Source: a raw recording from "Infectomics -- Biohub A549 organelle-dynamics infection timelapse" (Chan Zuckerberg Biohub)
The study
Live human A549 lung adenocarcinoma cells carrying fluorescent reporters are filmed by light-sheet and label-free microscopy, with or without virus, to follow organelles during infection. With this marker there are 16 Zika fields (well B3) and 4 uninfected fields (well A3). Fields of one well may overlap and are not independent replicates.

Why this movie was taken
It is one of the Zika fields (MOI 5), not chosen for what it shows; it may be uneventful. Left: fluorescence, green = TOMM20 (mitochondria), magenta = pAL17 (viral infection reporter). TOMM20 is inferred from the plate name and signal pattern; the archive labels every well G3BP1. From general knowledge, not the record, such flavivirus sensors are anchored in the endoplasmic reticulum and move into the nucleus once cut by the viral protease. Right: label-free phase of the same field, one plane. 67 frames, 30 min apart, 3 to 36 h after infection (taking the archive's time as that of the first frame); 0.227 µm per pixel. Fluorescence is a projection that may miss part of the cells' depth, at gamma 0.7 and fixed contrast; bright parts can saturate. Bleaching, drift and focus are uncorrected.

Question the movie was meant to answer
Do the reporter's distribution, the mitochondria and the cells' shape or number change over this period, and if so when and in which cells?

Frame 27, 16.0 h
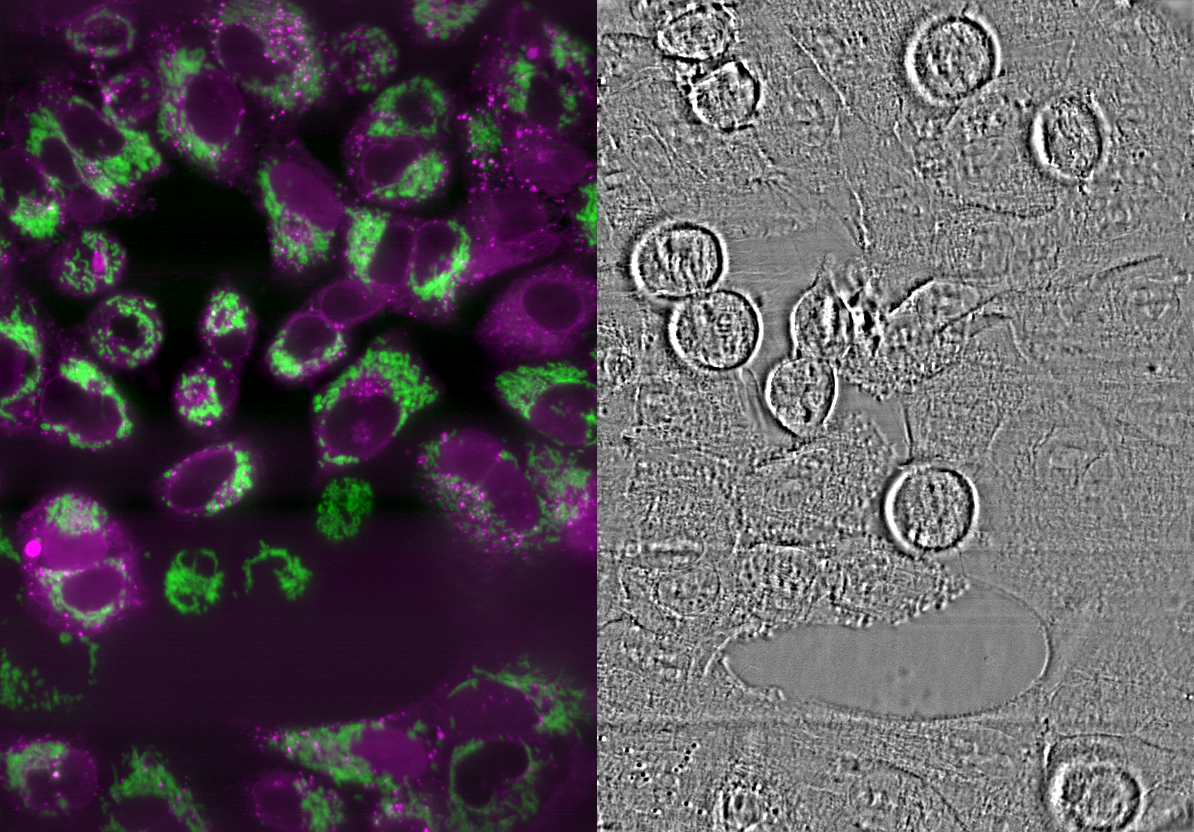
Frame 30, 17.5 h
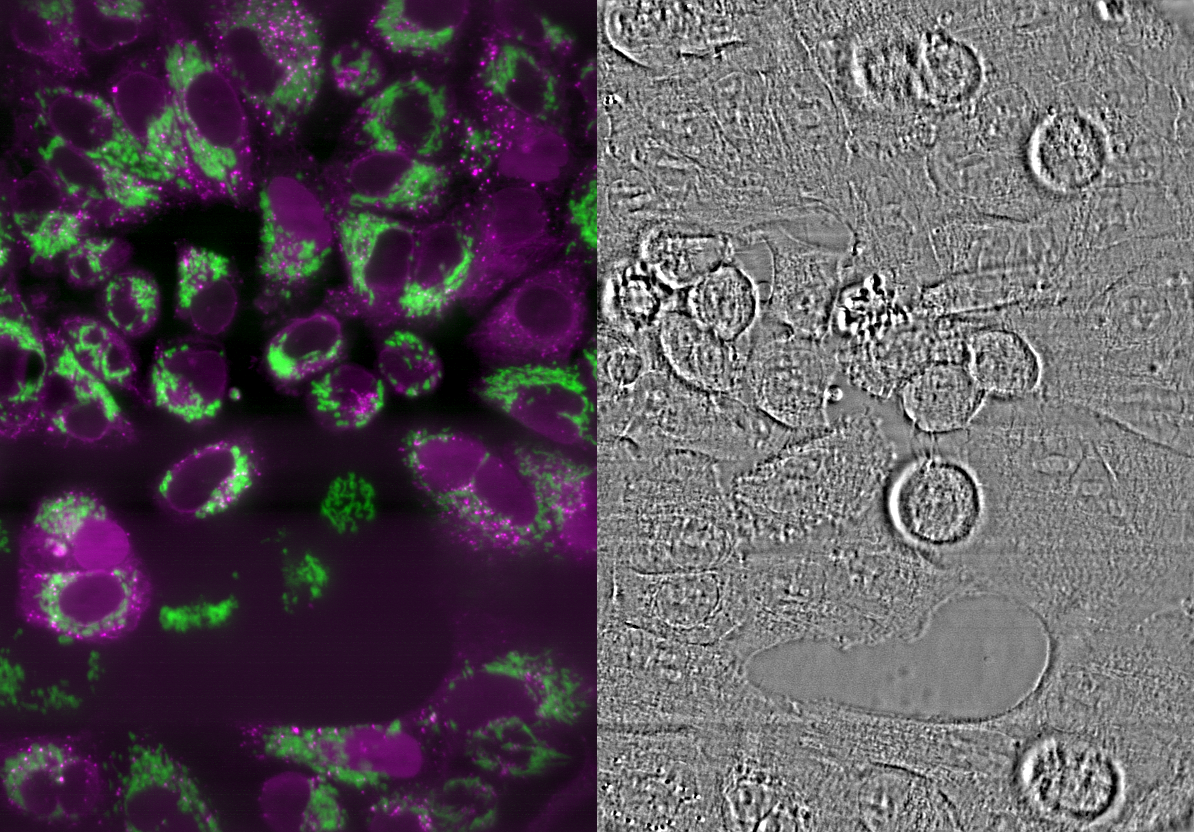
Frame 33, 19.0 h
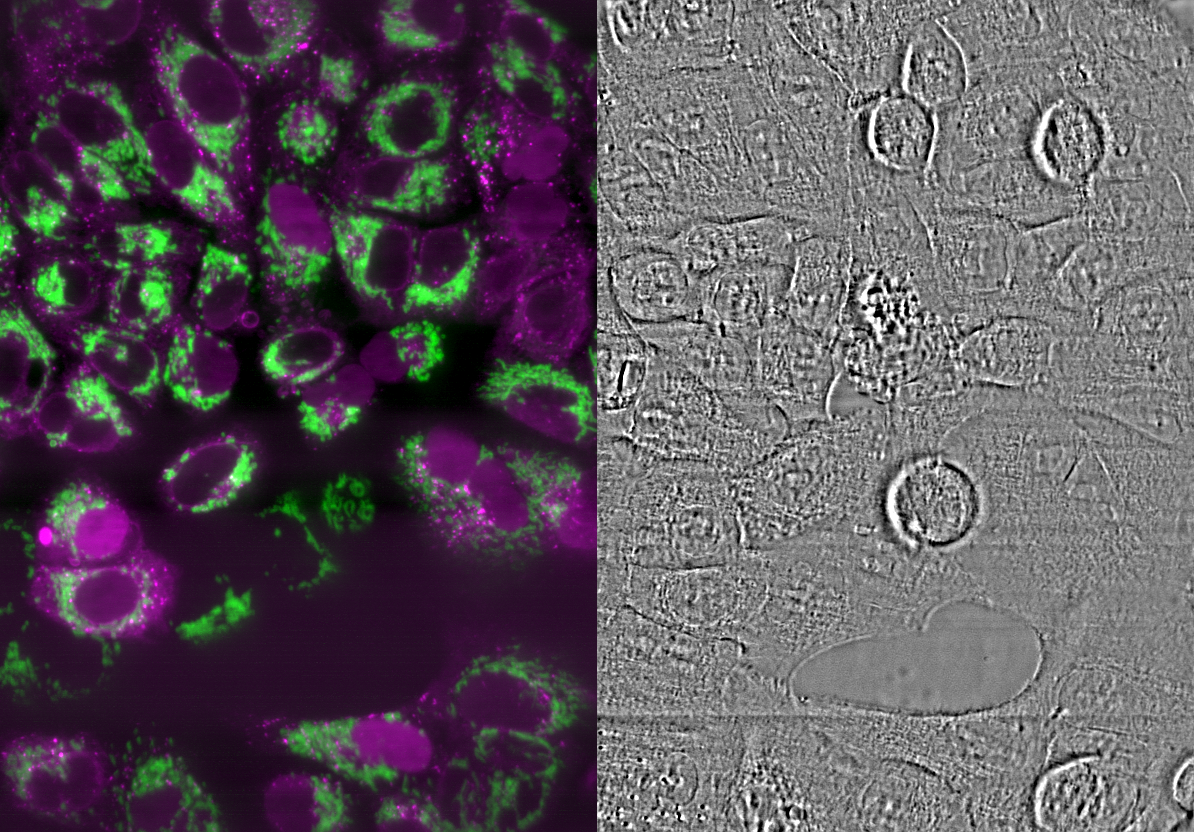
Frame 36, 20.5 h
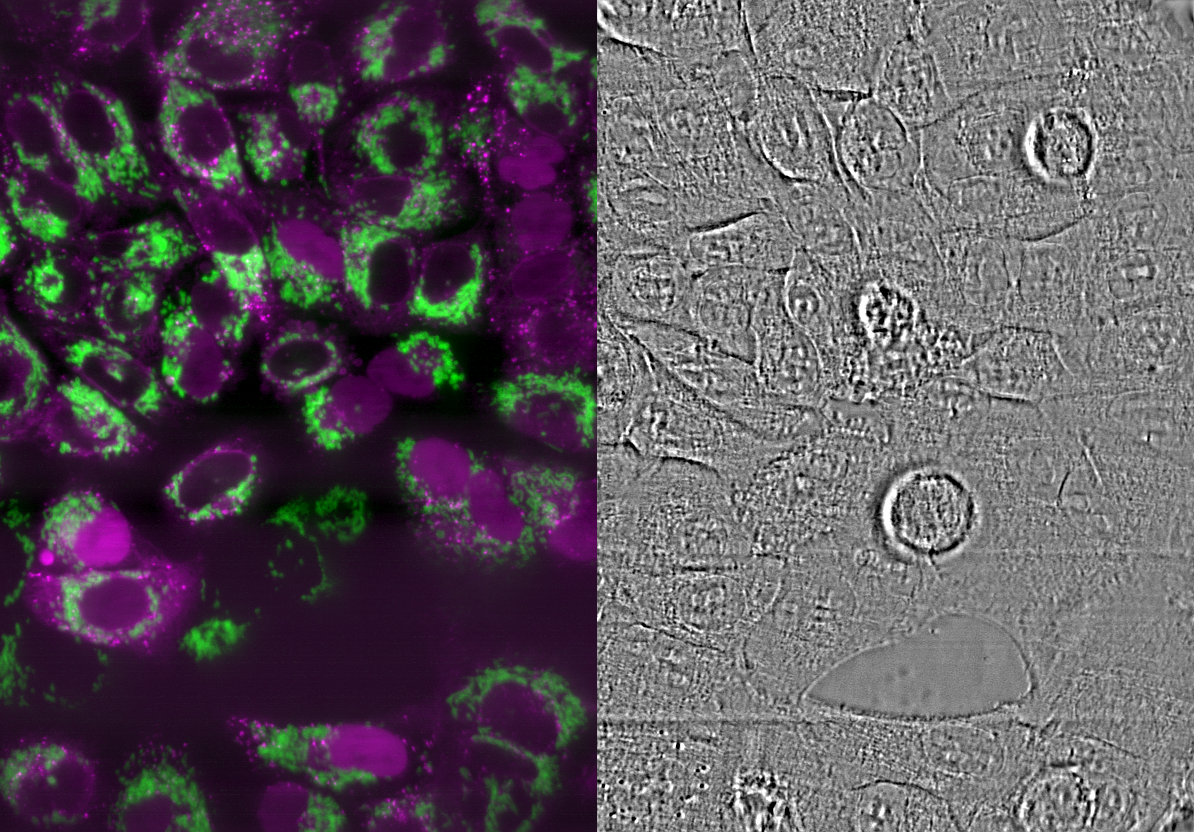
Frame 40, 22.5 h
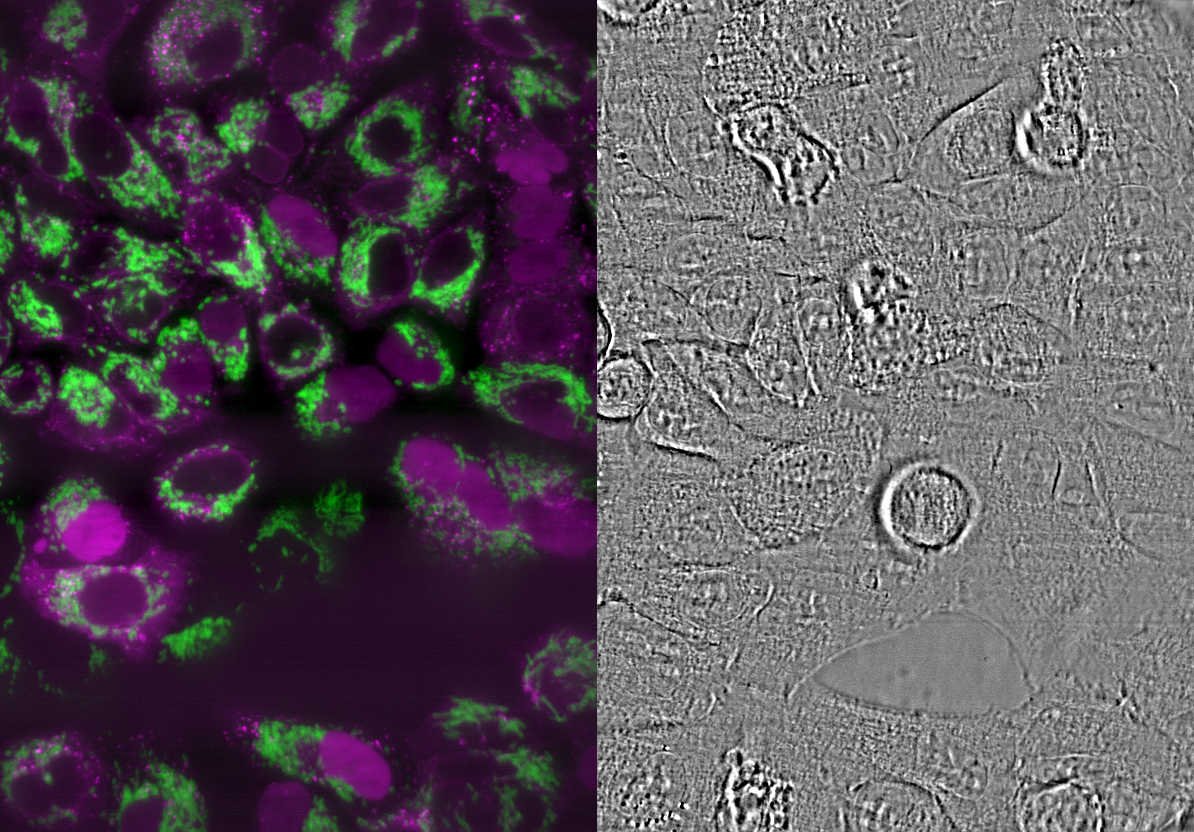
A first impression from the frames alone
The cell that failed cytokinesis may have survived its eruption and re-spread. Seen: it stays a smooth sphere from 14 to 24.5 h and erupts into large blebs at about 25.5 h. Notes 13-14 call this probable death. However, three reporter-poor TOMM20 patches (the sphere and the other cell's two daughters) are present before the eruption, and three patches in similar positions appear at 30-36 h. One is a compact patch where the sphere was. Phase then shows a rounded outline with a small dense body at its edge. Established: cells can leave a long mitotic arrest with violent blebbing and then flatten. Inference: the sphere may have slipped out of arrest or retried division, shedding a dense fragment. It could instead have died, its place taken by a neighbour, possibly one engulfing the corpse.

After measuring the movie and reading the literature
A failed divider erupts, re-spreads, then freezes
In a Zika-exposed culture, one cell that almost split in two and fused back stayed a ball for about 11 hours, burst into blebs without losing its mitochondria and probably flattened again, but about five hours later its mitochondria stopped moving, so it may have died late.

What cannot be tested comes first. These files hold no chromatin, caspase or depth information, so the mitotic state of the sphere and the death of the cell are inferences. All claims about regression, survival and freezing concern one cell.

The first reader's description holds. The cell has a metaphase plate at 10.5-12 h, two lobes at 12.5-13 h and a single contour by 13.5-14 h. It is a smooth sphere until 24.5 h and erupts at 25.5 h.

Did it die there? Its mitochondria break up at 25.5-26.5 h, form a ring of clumps at 27-29 h, and gather where the sphere had been by 31 h. TOMM20 in the territory it shares with the middle daughter does not fall lastingly: 826 at 25.0 h, 843 at 25.5 h, 743 at 26.0 h, 899 at 26.5 h. Both reporter-poor neighbours keep their own mitochondria, and the late patch is as reporter-poor as the middle one. Replacement is unlikely; survival of the eruption is favoured.

One other cell, in 1 of 2 other Zika fields, rounds at about 19 h with a plate-like figure, blebs at 33 h and clearly flattens. It shows that such an eruption is survivable. No sphere track of 4 h or more was found in 3 uninfected fields, but the detector is imperfect and each condition is one well.

The end was missed by the first reader and counts against lasting survival. From 31 h the patch is rigid. Whole-box correlation rises from 0.22-0.42 to 0.77-0.91, a step exaggerated by clumps moving apart. In small local windows it still rises, from 0.53-0.76 to 0.82-0.95, against 0.58-0.71 in the two neighbours. None of 441 uninfected windows reached 0.78, but some flat cells with intact nuclei in this well do, so rigidity is not proof of death. Granular phase and a dense body make death or a moribund state slightly likelier.

Could the images mislead? The projection may miss part of a sphere, so absolute TOMM20 amounts before and after are not comparable, and clump ownership at 26-29 h is by eye. Drift is absorbed by the shift search and frames are not repeated. A focus change could sharpen or blur the patch, but neighbours in the same frames do not freeze.

Nearest known work: A549 cells slip from drug-induced arrest and often die afterwards (PMC9520339). Furrow regression (PMC4891019) and mitotic errors in Zika-infected neural progenitors (PMC5180086) are also known. What is left is the order, regression before 11 h of rounding, in one cell. Cause, mechanism and any role of Zika are untested.

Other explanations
1. Died at the eruption (25.5 h) and its corpse is the late patch, about 14%. For: granular phase, dense body, final rigidity, stiffening already begun by 28 h. Against: clumps spread and rearranged for 5 h, no TOMM20 loss, smooth lamella-like edge at 27.5-28.5 h.
2. Died; the late patch is a neighbour that moved in, about 5%. Against: no incoming reporter-poor cell at 30-min steps; both other reporter-poor cells keep their own mitochondria. For: fields are crowded and the gap is closing.
3. Engulfed by the middle daughter or another neighbour, about 8%. For: late patch and dense body lie within a smooth rounded outline. Against: the patch lies beside, not inside, the middle daughter's mitochondrial ring. One phase plane cannot settle it.
4. The dense body is a shed fragment of this cell: plausible, unmarked, not shown.
5. The sphere was a rounded binucleate interphase cell rather than one held in mitosis: about even. For: mitochondria fill it, no plate. Against: abrupt elongation and blebbing exit like the second cell's, which had a plate-like figure.
6. Artefact: see the report; under 3% for the eruption and patch, as phase and fluorescence change in the same frames.
Zika as cause: cannot tell. This cell shows very little reporter anywhere, so its infection state cannot be read; one well per condition; phototoxicity is not excluded.

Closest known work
Nearest, PMC9520339 (opened by passages): A549 under antimitotic drugs show slippage (80-90%), death in mitosis, and relatively frequent death after slippage; its Figure 2A caption says time-lapse sequences of all three A549 fates are shown; under Taxol, mitochondrial permeabilisation comes within 24 h of post-slippage interphase. Same: A549, long rounding, exit, delayed failure. Differs: drug-induced arrest with no prior furrow; no virus. Left as new: the order of events in one cell, with furrow regression first, and TOMM20 followed through the eruption.
PMC4891019 (opened by passages): cytokinesis regression after chrysotile, daughters fusing into one multinucleate cell after 4-16 h in cytokinesis. Same: two lobes become one cell. Differs: fibres; passages read describe no 11 h rounded stage or eruption.
PMC5180086 (opened by passages): Zika-infected neural progenitors show abnormal mitoses, micronuclei, progeny death, and death in interphase after division. Same: virus, mitotic failure. Differs: cell type; passages read describe no furrow regression followed by re-rounding.
PMC6706241 (abstract only): failure to degrade B-type cyclins in anaphase blocks mitotic exit; a possible mechanism, untested here.
PMC3006339 (abstract only): slippage and death compete during arrest.

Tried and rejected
Against the reading, or weakening it: (a) whole-box rigidity step partly geometric; the local-window repeat kept the freeze but shows stiffening already at 28-29.5 h; (b) rigidity also marks flat cells with intact nuclei in the Zika well, so it is not a death test; (c) a 12% dip of territory TOMM20 at 26.0 h; (d) no plate after 14 h; (e) the late outline is about as wide as the former sphere, so the final state is not a well-spread cell.
First sphere template failed to follow the round cell in other2 before frame 51; a second template from that movie was added. With both, tracks of at least 4 h: main 3, other2 1, other4 0, uninfected 0, 0, 0. The two other long main tracks are not repeats: one is a reporter-positive body at (468,149), the other an edge-of-field cell with a clear nucleus. Because the second template comes from the cell it finds, that count is not an unbiased rate. Short tracks were not checked one by one, and 2-h sampled control sheets contain spheres the detector may miss; one small bright blebbed body in control other8 persists for hours from 4.5 h and looks like debris or a corpse.
Phase texture correlation in the same boxes also rises, from 0.11-0.32 to 0.32-0.53, but is noisier.
TOMM20 amount cannot be compared absolutely across shapes. The territory box cuts part of the sphere before 24 h, so only values from 24.5 h are used.
Not done: z-stack, virtual stains, the two Zika fields with missing frames, the fourth control.

